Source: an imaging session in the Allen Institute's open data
# One flash, three beats: inhibition in the visual cortex of a restless mouse

When this mouse held still, a familiar picture shown for a quarter of a second made the deeper inhibitory neurons imaged in its visual cortex respond three times. They rose when the picture appeared, rose again as it vanished, and rose a third time 300 ms later, with nothing on the screen. The beats came at about 4 per second, and the last two ran through the whole depth that was imaged. The third beat vanished when the wheel moved at only 2 cm/s.

The same population held a second surprise. About half of its cells climbed when a picture failed to appear, and when the flashes stopped for good these cells stayed high for minutes. Interneuron activity here depended as much on the animal's state, and on the time since the last picture, as on the picture itself.

## The cells and the task

Inhibitory interneurons are a minority of cortical neurons, and other work divides them into families. Parvalbumin (PV) cells pool local excitation and return fast inhibition. Somatostatin (SST) cells inhibit dendrites. Vasoactive intestinal peptide (VIP) cells mainly inhibit other interneurons, and neurogliaform cells spread slow inhibition near the surface. In this 16-week-old female, the calcium indicator jGCaMP8s was targeted to all inhibitory cells. The families were therefore seen together, but no cell's family is known.

Two-photon imaging followed 489 cell bodies in primary visual cortex, in eight planes from 44 to 314 µm deep, about 11 times a second. "Superficial" below means above 100 µm, and "deep" means below 200 µm. Activity is given as ΔF/F, the change in fluorescence as a percentage of baseline.

For an hour, one of eight natural images, the training set in this protocol, flashed for 250 ms every 750 ms. The mouse earned water by licking when the image changed. There were 131 changes, five of them rewarded automatically, and 173 flashes were omitted. Five minutes of grey screen came before and after the task, and a short film, shown ten times, ended the session.

The mouse was accurate but impatient. It caught 116 of 126 test changes, with a median reaction time of about 360 ms. It also began a bout of licking every 3.4 s or so, and early licks aborted 86% of trials, postponing the change. Each image therefore stayed for a long run, typically 26 flashes. The mouse hardly ran, advancing at 0.6 cm/s on average, and alternated between sitting and shuffling. No pupil or eye measurements were available, so the wheel and the tongue are the only signs of arousal.

## 1. The inhibitory network rings after a repeated image

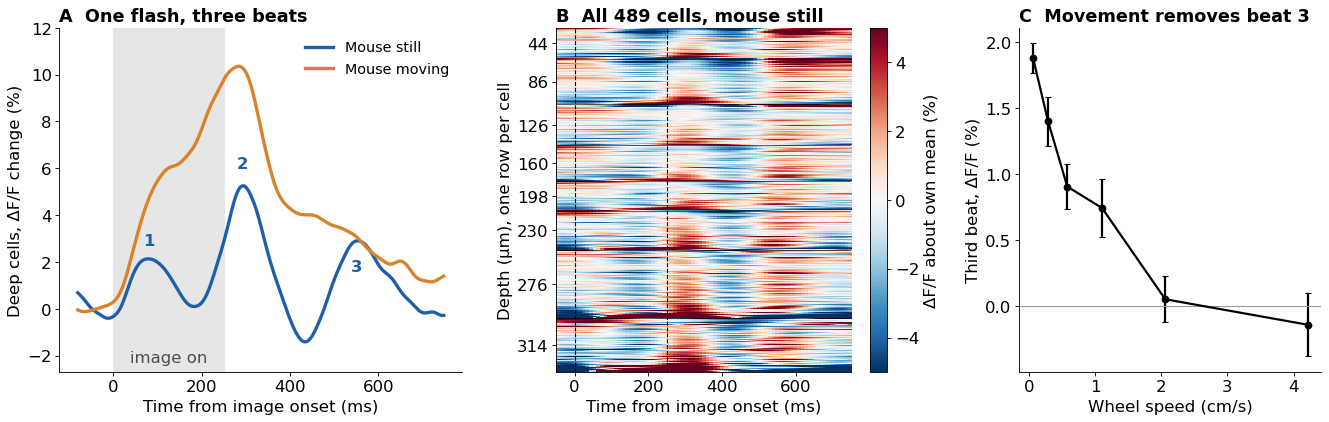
On 870 repeated flashes during which the mouse neither moved nor licked, the deep cells peaked at about 80, 290 and 550 ms after image onset (panel A). Such fine timing is visible because the flashes fell at varying moments between imaging frames, although all three times may share an error of a few tens of milliseconds. The second beat was the largest, about 5% ΔF/F. The third peaked 3 to 4% above the troughs on either side. Averaged over 80 ms, the measure used from here on, it was 1.7%, and it kept its size through the early, middle and late parts of the task.

The third beat was significant in 349 cells, or 71%, against at most four cells when flash times were scrambled. It was about equally common in superficial cells (71%) and deep cells (74%), but the sequence differed with depth (panel B). Cells at 160 µm and above barely showed the first beat and dipped during the image. In superficial cells the third rise was the largest, and often lasted until the next flash.

The neuropil, the mesh of inhibitory axons and dendrites around the cell bodies, rang too, and some of its light reaches each cell. Subtracting the surrounding signal in full left 53% of cells with a third beat, and deliberately subtracting 20% too much left 29%. The rhythm is secure, but the exact share of cells is not.

The second beat looks like a response to the image going off, and partly it is. Some flashes happened to be 17 ms short. These brought the second and third beats forward by roughly 20 ms and left the first in place, although flashes 17 ms too long delayed them much less. Yet the second beat peaked only 210 ms after the first, although the image lasted 250 ms. The third came well after any change on the screen, like an echo of the second. Its size also depended on the picture, ranging from 0.4% to 2.9% across the eight images.

Electrical recordings in other mice show that familiar stimuli evoke oscillations near 5 Hz in this area (Gao, Lim and Chubykin, 2021). The likely mechanism here is a damped rebound, in which each burst is followed by a lull and each lull by another burst. The loop between thalamus and cortex is a plausible source, but that is a guess. The flash lasts about one cycle, so its ending may push the circuit just as it is rebounding anyway, and may help to set the pace. The ringing is not a clock that predicts the next image: no fourth beat appeared when the next flash was omitted, although only 31 omissions were still enough to test this.

## 2. Slight movement switches the ringing off

The third beat shrank steadily with wheel speed, even on flashes with no licking (panel C above). It measured 1.9% when the wheel was at rest, 0.9% at about 0.6 cm/s, and nothing at 2 cm/s. Movement did not weaken the visual response. It doubled the peak, to about 10%, on a baseline already more than 20 points higher, and filled in the troughs, so that three beats became one broad hump. The state before the flash already mattered: the third beat was 1.1% after a still moment and 0.4% after a moving one. Brain motion is a poor explanation for a signal that is largest when the animal moves least.

The film showed that the rhythm does not need regular flashes. During the film, the deep neuropil carried two to three times as much power near 4 Hz when the mouse sat as when it moved. Removing the average response to the film left that power intact, so the film's own timing did not account for it. The still mouse had only a third as much on the grey screen just before the film, and a sixth as much on the opening one. Strong ringing seems to need both visual input and a quiet animal.

The probable cause is that arousal depolarises thalamic and cortical neurons and removes the lulls on which rebounds depend. The switch was sharper here than in earlier work summarised by Gao and colleagues, where the oscillation was larger at rest but remained strong during movement.

## 3. A change of image recruits almost every interneuron

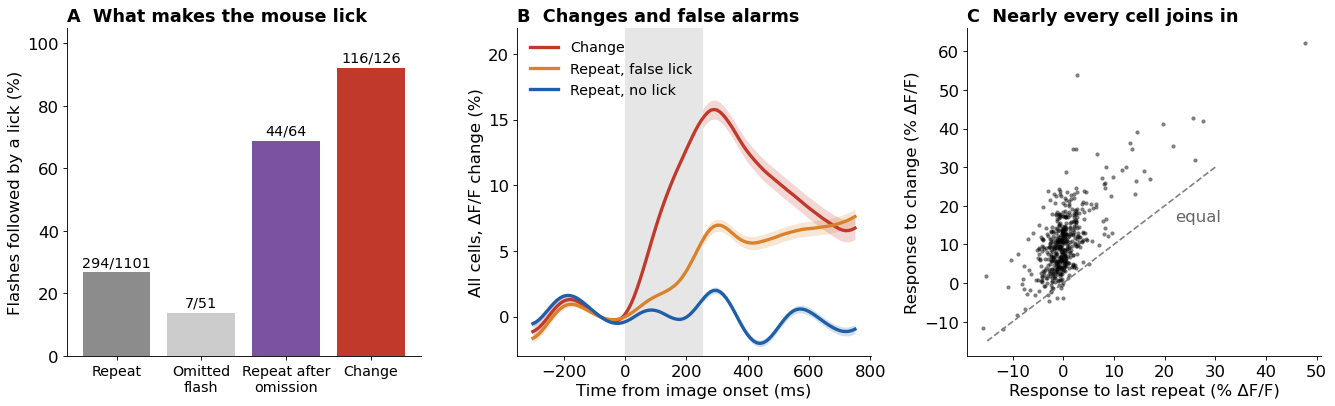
A change from one training image to another raised the average cell by 10.8% ΔF/F between 50 and 350 ms after onset. The repeat just before it gave 0.3%, and all repeats after a similar pause in licking gave 1.3%. In all, 436 cells (89%) responded significantly more to the change than to the preceding repeat, and one responded less (panel C). With the neuropil subtracted in full, the share was 70%. The response doubled with depth, from 7% in the top plane to 15% in the bottom one. Changes produced no third beat, but the mouse was licking by then, so the change and the movement cannot be separated on that point.

Licking does not explain the main response. Between 50 and 150 ms after onset, well before the typical lick, the population already distinguished changes from repeats on held-out flashes. It scored 0.93 on a scale where 0.5 is chance and 1 is perfect, while the wheel scored 0.63. The ten changes that the mouse missed still evoked 7.7%.

This impatient mouse also supplied 294 false alarms after a pause in licking (panel A), and they looked little like perceived changes (panel B). They evoked 3.7%, and activity built late, along with the movement. Their early pattern lay only 9% of the way from an ignored repeat to a true change. Most false alarms were probably impulses that did not begin as a change signal in these cells.

The likely mechanism of the change response is adaptation that is specific to each image. Repetition weakens the excitatory pathways that one picture uses, and a different picture arrives through rested ones. Interneurons pool many such pathways, so nearly all of them feel the difference. A model built on depressing synapses reproduces both neural adaptation and the errors of mice in this task (Hu and colleagues, 2021).

## 4. About half of the interneurons climb when an image is missing

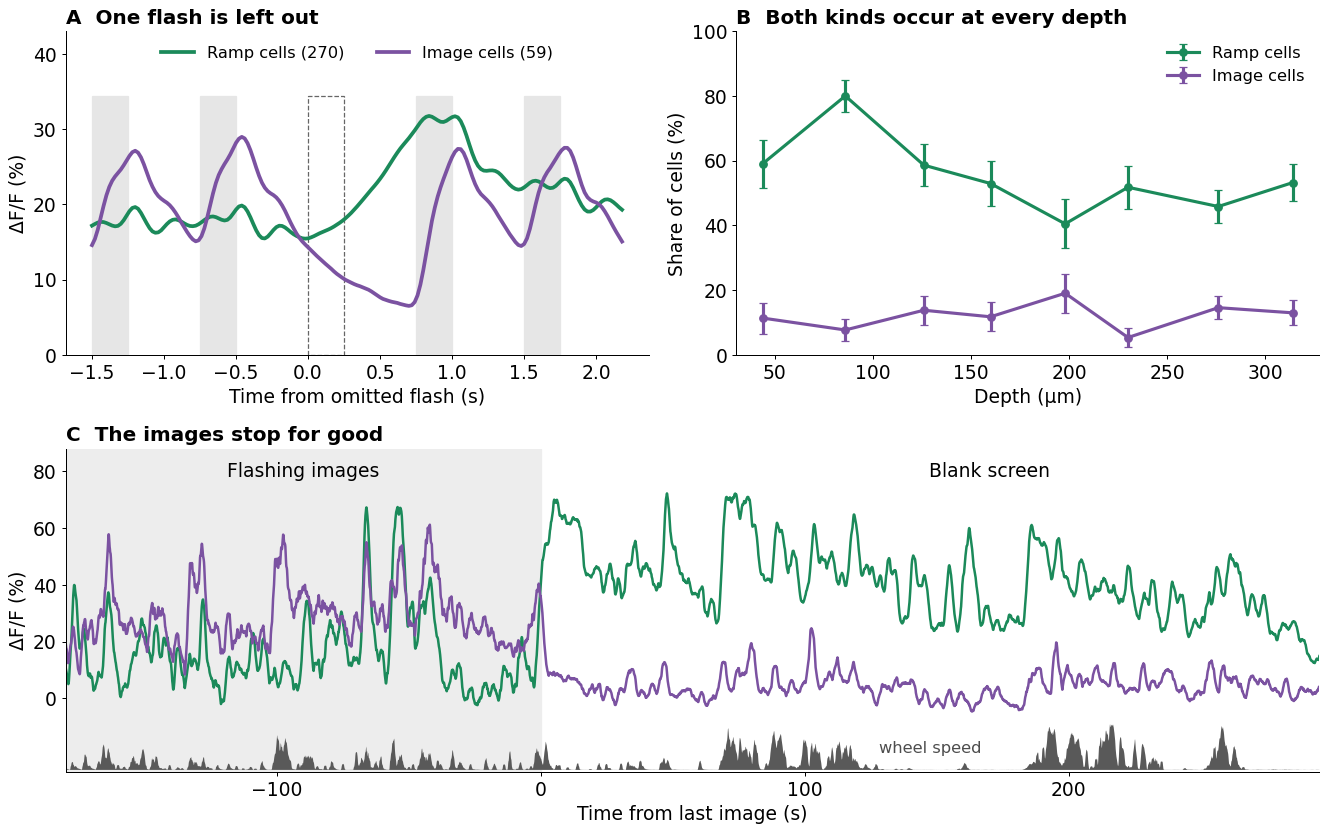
An omission split the population (panel A). In 270 cells (55%), here called ramp cells, activity climbed smoothly by an average of 11% ΔF/F until the next image arrived. Their share ranges from 44% to 67% according to which moment around the missing onset is taken as the starting level. In 59 cells (12%), here called image cells, activity sank, and nine in ten of these were driven by ordinary flashes. The size of each cell's ramp was stable between the first and second halves of the omissions (correlation 0.89). Ordinary flashes treated as if they were omissions yielded no ramp cells.

Omission ramps with familiar images are a known property of VIP cells (Garrett and colleagues, 2020). Fittingly, ramp cells were most common near the surface, reaching 80% at 86 µm (panel B). But they also made up roughly half of the deep cells, far more than VIP cells are thought to supply. They remained 44% of all cells when the mouse was still, and 47% after full subtraction of the neuropil. Other families very probably ramp too. Ramp cells were also as likely to ring as the population at large (73%), so ringing and ramping do not mark separate populations.

Omissions fooled the mouse. After a pause in licking, it licked at 69% of the images that followed an omission, against 27% of ordinary repeats, although those images were never changes. The synaptic depression model predicts this error, because a longer gap lets the pathway recover. One might expect the ramp to prime that lick, but the data point the other way. Ramps were half as large before the 44 licks as before the 20 withheld responses (9% against 18%). Wheel movement predicted the choice about equally well, so both may reflect a shared state.

## 5. When the images stop, the ramp becomes a plateau

The end of the task was in effect an omission five minutes long (panel C above). Ramp cells rose from 17% ΔF/F in the last two minutes of flashes to 49% in the first minute of grey. They were still at 30% in the fifth minute. Image cells fell from 30% to 4% within seconds and stayed there. Across all cells, the ramp during a single omission predicted the size of this lasting step (rank correlation 0.62). The start of the task had done the reverse, lowering ramp cells by 12 points and raising image cells by 14.

The mouse moved less in that first minute than before, and the step remained when only still moments were compared. It appeared in the raw fluorescence and was too abrupt to be drift. The average rise across all cells exceeded that at any comparable moment in the task. The last reward came 4 s before the end, and the rise began about a second early, as the mouse drank and shuffled. But earlier rewards lifted ramp cells by only about 10 points, for a few seconds.

The simplest reading is that the stream of images holds the ramp cells down, and that an omission shows the first second of their release. They would then need no knowledge of when the next image is due. Spike recordings in the same task support this: visual cortical neurons ramp straight through the time of the missing image (Nitzan and Buzsáki, 2025). Image cells could supply the restraint, if they are SST cells, which are known to inhibit VIP and PV cells. That identity is a guess.

Release alone does not explain the plateau's height, because ramp cells averaged under 20% on the grey screen before the task. An hour of stimulation may leave a slow rebound, or the end of rewards may arouse the mouse. Slow drift also weakens comparisons made an hour apart, and the task ended only once.

## 6. Modestly tuned cells jointly identify the image

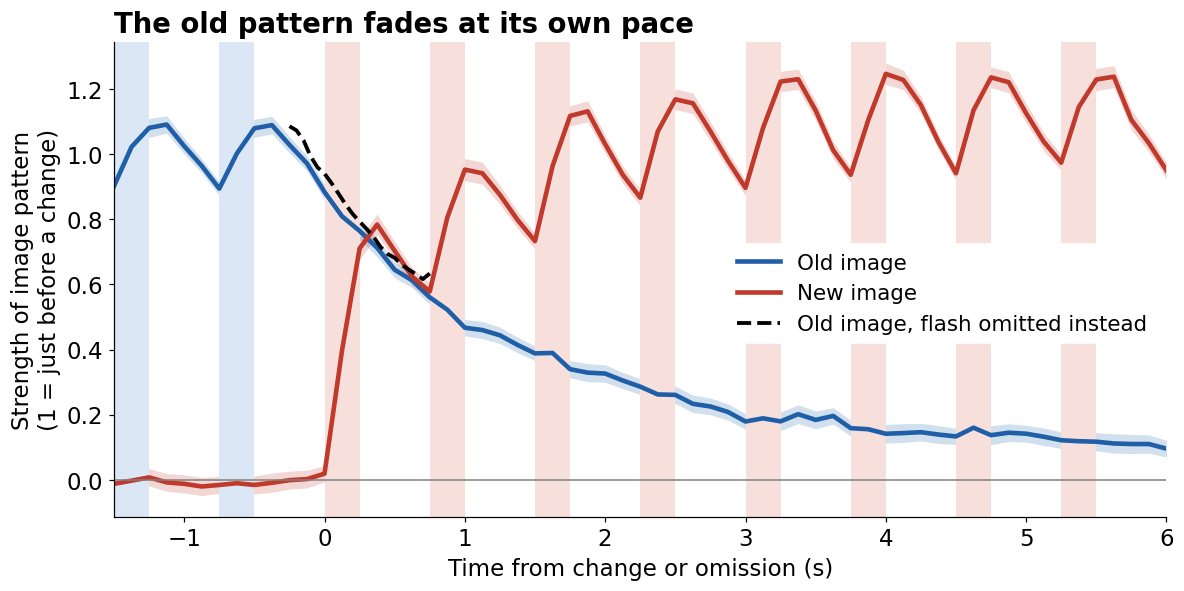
Most single interneurons were imperfect witnesses to which picture was on. Although 80% had some significant preference, image identity explained only about 5% of the flash-to-flash variation in a typical cell's activity. It explained more than 10% in about a quarter of the cells, and about 15% in a typical image cell. The preference lay mainly in a level that carried over from one flash to the next. In the small step that each repeat added to that level, identity explained only 1 to 2%.

Together the cells were almost infallible. Their pattern late in the grey gap identified the preceding image on 99.7% of held-out repeats, where chance is 12.5%, and the ten most selective cells alone reached 74%. At the end of an omission, more than a second after the picture had gone, the whole population was still right 93% of the time. The neuropil alone reached only 73% in the gap, so much of this detail belongs to individual cells. Stable biases in each interneuron's excitatory inputs would be enough to produce it.

The old pattern took a little over a second to fall from its last peak to half, which it reached about 0.8 s after a change. The new one built up over three or four flashes. It is tempting to call this the memory that the task requires, but one result argues against that. The old pattern faded equally fast whether a new image arrived or the screen stayed blank, reaching 61% and 64% of its earlier strength after 0.6 s. An actively held memory might well be disturbed by a new picture, whereas leftover calcium would not be. Much of the persistence is probably calcium outlasting the spikes.

## 7. Interneuron activity is dense, shared and tied to movement

These cells did not behave like sparse detectors. On a typical single change, 74% of them rose, against 50%, the chance level, on a repeat. Their responses to changes had a median sparseness of 0.28, where 0 means equal responses to all eight images and 1 means a response to only one. The median cell produced about four large calcium transients a minute, each about 1.2 s wide and 70% ΔF/F high, on top of continuous fluctuation. Superficial cells were more burst-like than deep ones.

One shared fluctuation accounted for 31% of the variance during the task. Correlations between cells barely fell with horizontal distance, from 0.28 within 50 µm to 0.25 beyond 300 µm. The common activity followed movement (correlation about 0.5), and 88% of cells rose with wheel speed during the task.

That link varied with context. Moving added 18% ΔF/F to the average cell during the task and 35% during the film. It added only 10% on the final grey screen, where activity was already high and 28% of cells fell with movement. Those last two periods each held only about seven bouts of movement. Pakan and colleagues (2016) found that locomotion recruits interneurons more broadly during visual stimulation than in darkness, and arousal may amplify whatever excitation reaches them. Vision is not the whole explanation here, however, since movement added 17% on the opening grey screen, as much as in the task.

## What this session adds

In this one mouse, a single inhibitory population worked on three time scales. It rang over fractions of a second when the animal was quiet, climbed over a second when input was withheld, and stayed elevated for minutes when input ended. The recording does not show which families carry each pattern, whether training created the ringing, or how much inhibition reached the excitatory neurons, since some interneurons silence others. It does show that with a few centimetres per second of shuffling, the interneurons' response to a picture changes in shape as well as in size.

